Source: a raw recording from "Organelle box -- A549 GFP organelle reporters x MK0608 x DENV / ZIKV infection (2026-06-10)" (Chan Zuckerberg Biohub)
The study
Live A549 human lung adenocarcinoma cells carrying a GFP organelle marker and an mCherry virus reporter are filmed with or without dengue or Zika virus, and with MK-0608, a chemical inhibitor of viral genome replication, or its solvent DMSO.

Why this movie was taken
It is one field of well 07, uninfected with DMSO, among recordings with this marker that also cover uninfected plus MK-0608 (30 µM) and dengue with either treatment. Nobody chose it for what it shows. Top left: GFP-G3BP1 (stress granule marker), maximum projection that may not span the cells' whole depth. Top right: label-free phase, one plane. Bottom left: mCherry pAL40, a dengue infection sensor; from general knowledge, such sensors are anchored in the endoplasmic reticulum and move into the nucleus once cut by the viral protease. Bottom right: merge, GFP green, mCherry magenta. Spinning-disk confocal, 0.352 µm per pixel. Four frames, at 0, 6, 12 and 18 h after the first; cells can move, divide or detach unseen between them. Fluorescence is reduced in size, with gamma 0.7 and fixed contrast; the brightest parts can saturate. Bleaching, drift and focus are uncorrected. Fields of one well may overlap.

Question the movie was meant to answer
Without virus and with vehicle only, how do G3BP1, the sensor and the cells look, and does anything change over 18 h?

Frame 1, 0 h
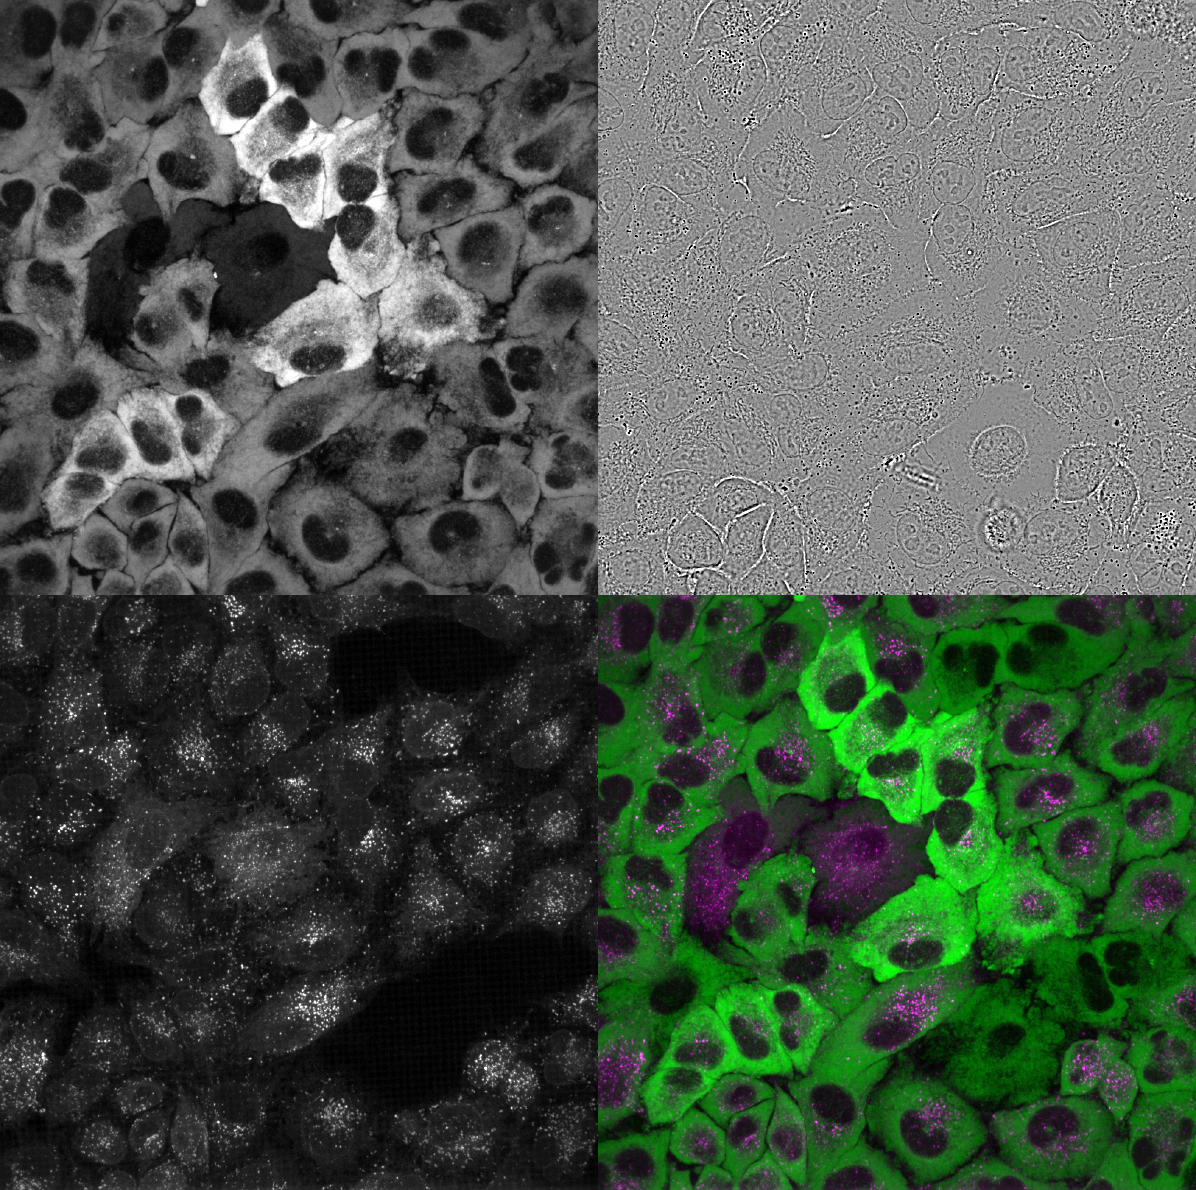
These A549 cells, a near-confluent epithelial sheet, are resting without an active stress response. G3BP1 is an RNA-binding protein that normally stays dispersed in the cytoplasm. When translation initiation stalls and untranslated mRNA accumulates, it condenses with that RNA into stress granules. Here GFP-G3BP1 fills the cytoplasm, is largely excluded from nuclei, and forms no field of large granules; the few tiny bright specks beside some nuclei are too sparse to call stress granules.

Expression differs strongly between cells. Adjacent groups of high expressers, the larger with about seven cells, are probably sister lineages, while two neighbouring cells have low GFP yet carry the sensor. Conversely, some GFP-positive cells lack sensor signal, so they cannot report protease activity.

The pAL40 sensor should stay tethered to the ER until dengue protease cuts it; a related reporter works this way (PMC9640912). It appears as a faint haze with clustered perinuclear puncta, perhaps mCherry accumulating in lysosomes. The haze is about as strong over nuclei as in the cytoplasm around them, as expected if ER above or below each nucleus is projected onto it, and no nucleus is brightly filled. Haze in the low-GFP cells is about twice that of other sensor-positive cells, over nucleus and cytoplasm alike, so it suggests more sensor, not cleavage.

Phase shows mostly spread cells with intact nuclei, plus a small granular round body with no matching G3BP1 signal, more like a dying cell or fragment lying on the sheet than a dividing cell. With only DMSO and no virus, this field sets the baseline for spontaneous granules, sensor background and growth over 18 h.

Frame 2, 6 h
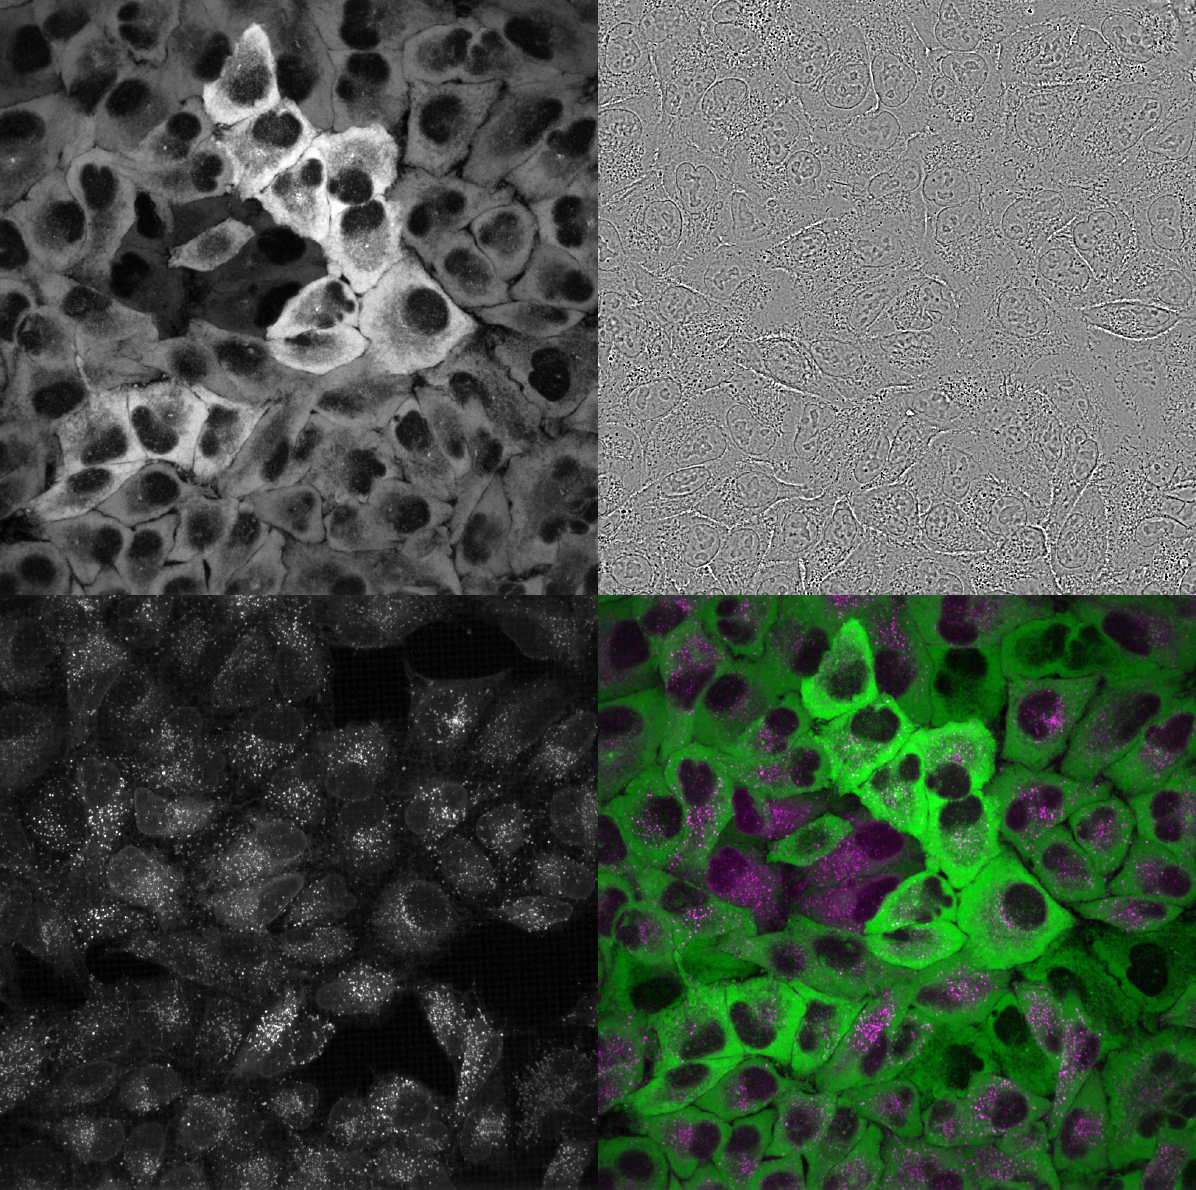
The uninfected sheet keeps growing and rearranging, still without a stress response. Where one large high-G3BP1 cell lay, two smaller cells of matching brightness now sit side by side, most likely daughters of a division missed between frames, taking this group from about seven cells to eight. The low-GFP patch now holds four nuclei where it had two, so it probably grew by division too. Shared expression within these groups supports the earlier lineage guess.

Cells also migrate: elongated, sensor-bright cells now lie across the sensor-free area, splitting it. These neighbours have probably crawled in, since new expression would not explain their changed shape and packing. A GFP-positive spindle cell likewise lies across the low-GFP patch. The round body seen in phase is gone, its fate unseen.

G3BP1 stays diffuse in the cytoplasm, with only a few small perinuclear specks, so widespread translational arrest is unlikely at this time point. The sensor remains punctate, and nuclei still carry only the faint haze also seen around them. The low-GFP cells, with their stronger haze, show no bright nuclear filling either, so this remains baseline background rather than evidence of cleavage.

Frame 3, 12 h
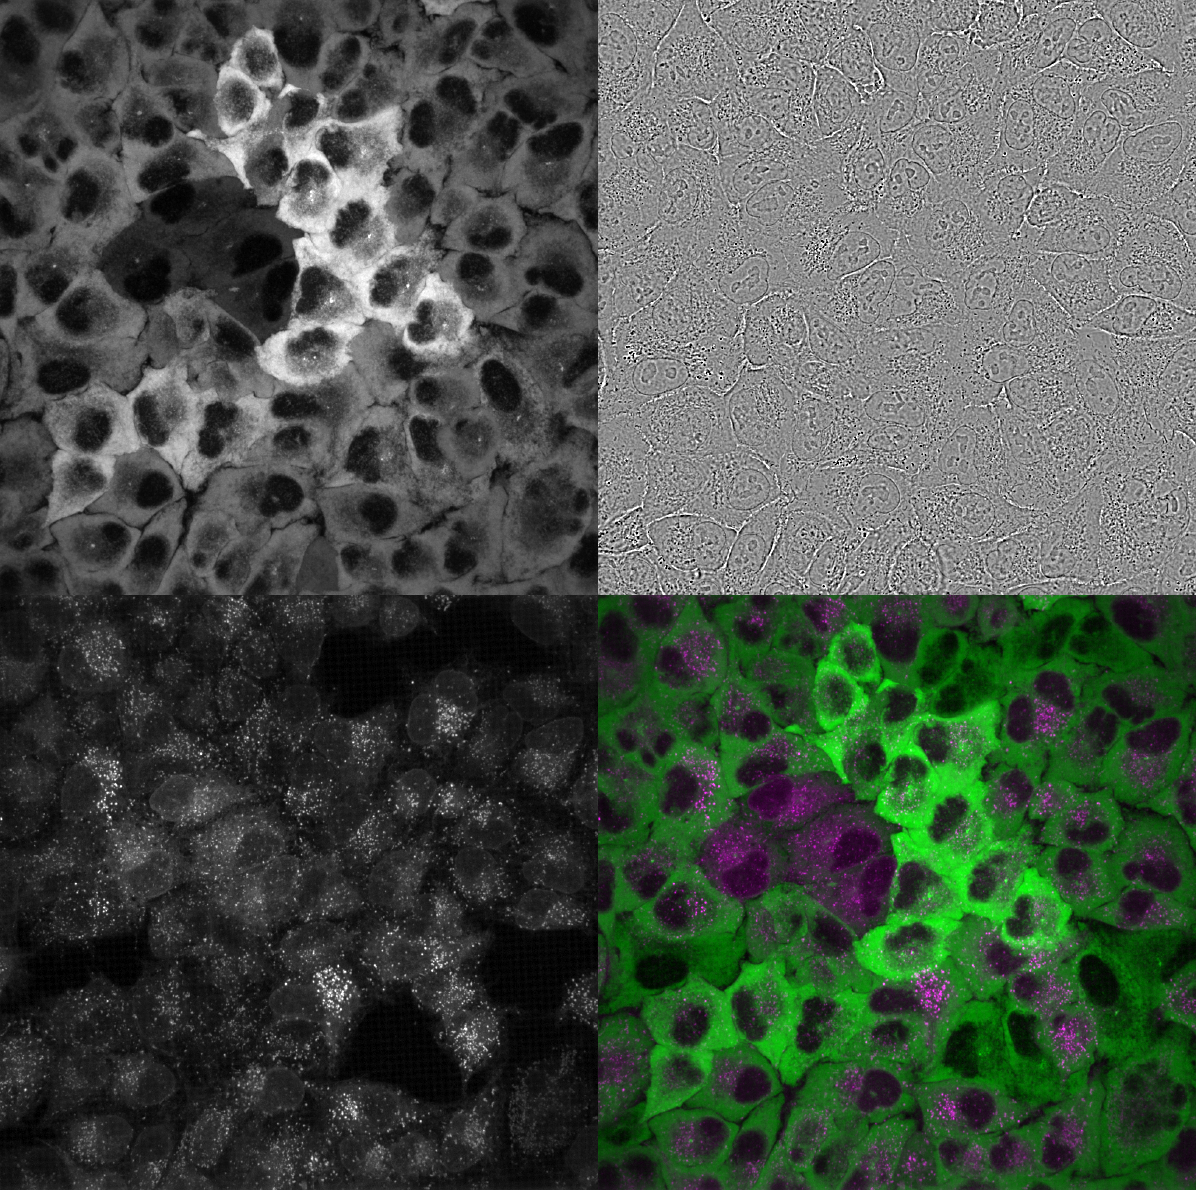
The uninfected sheet keeps dividing and reshuffling, with no general stress response. At the lower edge of the field, one cell has rounded in phase and G3BP1 fills it evenly with no dark nucleus, as expected in mitosis once the nuclear envelope breaks down. Elsewhere divisions were missed: at the tip of the larger high-G3BP1 group two small cells occupy the place of one, and two more lie near where its largest member was. The group now has about eleven cells, up from eight. The low-GFP patch still shows about four nuclei, but the GFP-positive spindle cell that crossed it is no longer there, so its cells now adjoin directly.

Several high expressers now show clearer bright G3BP1 specks, gathered on one side of the nucleus. In other work, G3BP1 overexpression alone can drive condensation (PMC13036192), so these may be small condensates; aggregates or lysosomal GFP are also possible. Their scarcity, with most G3BP1 still diffuse, argues against widespread translational arrest.

The sensor stays punctate and is no stronger over nuclei than in the haze around them, so nothing suggests cleavage. Its brightest cells, elongated earlier, now look more compact, consistent with ongoing crawling and repacking.

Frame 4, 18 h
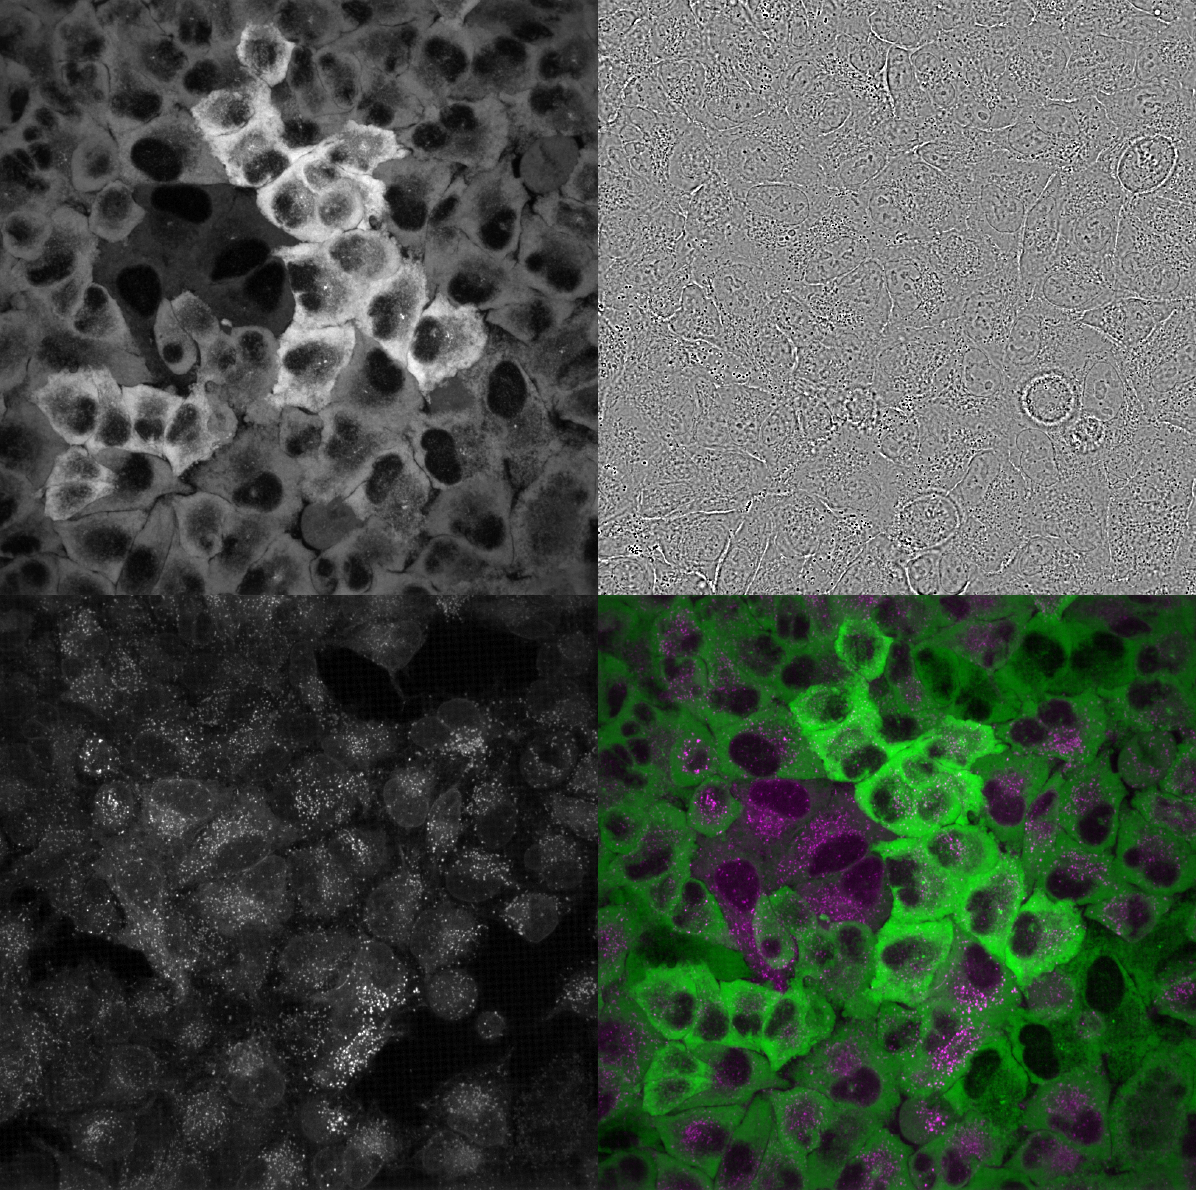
The uninfected sheet is still proliferating, and this frame catches several cells in division. Three cells are rounded in phase, and G3BP1 fills them evenly with no dark round nucleus, as expected once the nuclear envelope breaks down in mitosis. In one, a narrow bar excludes both G3BP1 and sensor, most likely chromosomes aligned on a metaphase plate. The sensor haze across these cells is therefore not evidence of protease cleavage. Near where a cell was rounded at the lower edge six hours ago, two small cells now sit side by side, probably its daughters. A smaller granular round body beside one mitotic cell could be a dying cell or fragment.

In the smaller high-G3BP1 group, one cell has been replaced by two, probably through a missed division. Its row of three cells now shows four nuclei, though one of those cells already had a two-lobed nucleus, so a division there is less certain. The larger group has about twelve cells.

Migration continues too. The sensor-bright cells have shifted and elongated again, letting the sensor-free areas join, while a low-GFP cell extends a tail around a neighbour. G3BP1 specks remain sparse but are still distinct in several high expressers. The sensor remains punctate, with interphase nuclei no brighter than the surrounding haze. Over 18 h, vehicle alone gives growth and rearrangement without a general stress-granule response or convincing sensor activation.

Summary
G3BP1 is a cytoplasmic RNA-binding protein that condenses into stress granules when translation initiation stalls. The pAL40 sensor probably sits in the ER and would send mCherry into the nucleus once cut by dengue protease. At 0 h, these near-confluent A549 cells keep G3BP1 dispersed in the cytoplasm and show the sensor as haze and perinuclear puncta. By 6 h, a large high-G3BP1 cell has been replaced by two smaller ones, and the low-GFP patch has gone from two nuclei to four, probably through divisions missed between frames. Sensor-positive cells have also entered sensor-free territory. At 12 h, more small high-G3BP1 pairs have appeared, one rounded cell at the field edge is probably in mitosis, and sparse G3BP1 specks are clearer beside some nuclei. At 18 h, three rounded cells with evenly spread G3BP1 are probably in mitosis, one with a likely metaphase plate. The larger high-G3BP1 group grows from about seven cells to twelve, a doubling time near 23 h if none entered or left, close to the 27 h reported for A549 (PMC2657126). The sheet proliferates and rearranges throughout, without a general stress-granule response.

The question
Without virus and with DMSO, G3BP1 stays mostly diffuse in the cytoplasm with sparse specks. The sensor stays punctate, with nuclei about as bright as the cytoplasmic haze around them (median ratio 1.0 to 1.15 in all frames). In a dengue plus DMSO recording of this set, that ratio rises to about 20 by 18 h and some adjoining cells fill with G3BP1 granules, so both responses would have been recognised here. The main change is cellular: the sheet becomes more crowded, cells move, and mitotic-looking cells are caught at 12 and 18 h. GFP also dims by about a fifth overall, which bleaching could explain. The movie answers clearly that no widespread stress-granule response or sensor activation is present in any of the four frames. It answers only partly for subtler changes: brief granules could form and dissolve within six hours, slight cleavage could hide in the nuclear haze that ER in projection would give, and sensor-negative cells report nothing. One field cannot show DMSO's own effect, which needs an untreated control.

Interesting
1. Groups of neighbouring cells keep similar GFP-G3BP1 levels over 18 h, including the low-GFP patch. Expression is probably inherited through divisions (fairly confident). The low-GFP cells hold about twice the sensor haze of other sensor-positive cells in every frame, so any silencing or loss would affect the GFP transgene, not expression in general (unsure of mechanism). Frequent imaging with lineage tracking, then sorting and regrowing dim cells, would test this.

2. Sparse G3BP1 specks gather beside nuclei, most clearly in high expressers at 12 and 18 h. They could be overexpression condensates, aggregates or GFP in lysosomes (low confidence, since brightness aids detection). Co-staining for poly(A) RNA, eIF3 and LAMP1, plus cycloheximide, which inhibits stress granules, would separate these.

3. Sensor puncta vary greatly between cells and persist without virus. They may be mCherry surviving lysosomal turnover of the ER-anchored sensor, since red fluorescent protein resists lysosomal proteases and accumulates there under basal conditions (PMC9385206; moderate confidence). LysoTracker, LAMP1 staining and autophagy inhibition would test this. Whether puncta-rich cells still retain enough ER-anchored sensor to report infection could be checked by expressing the dengue protease.

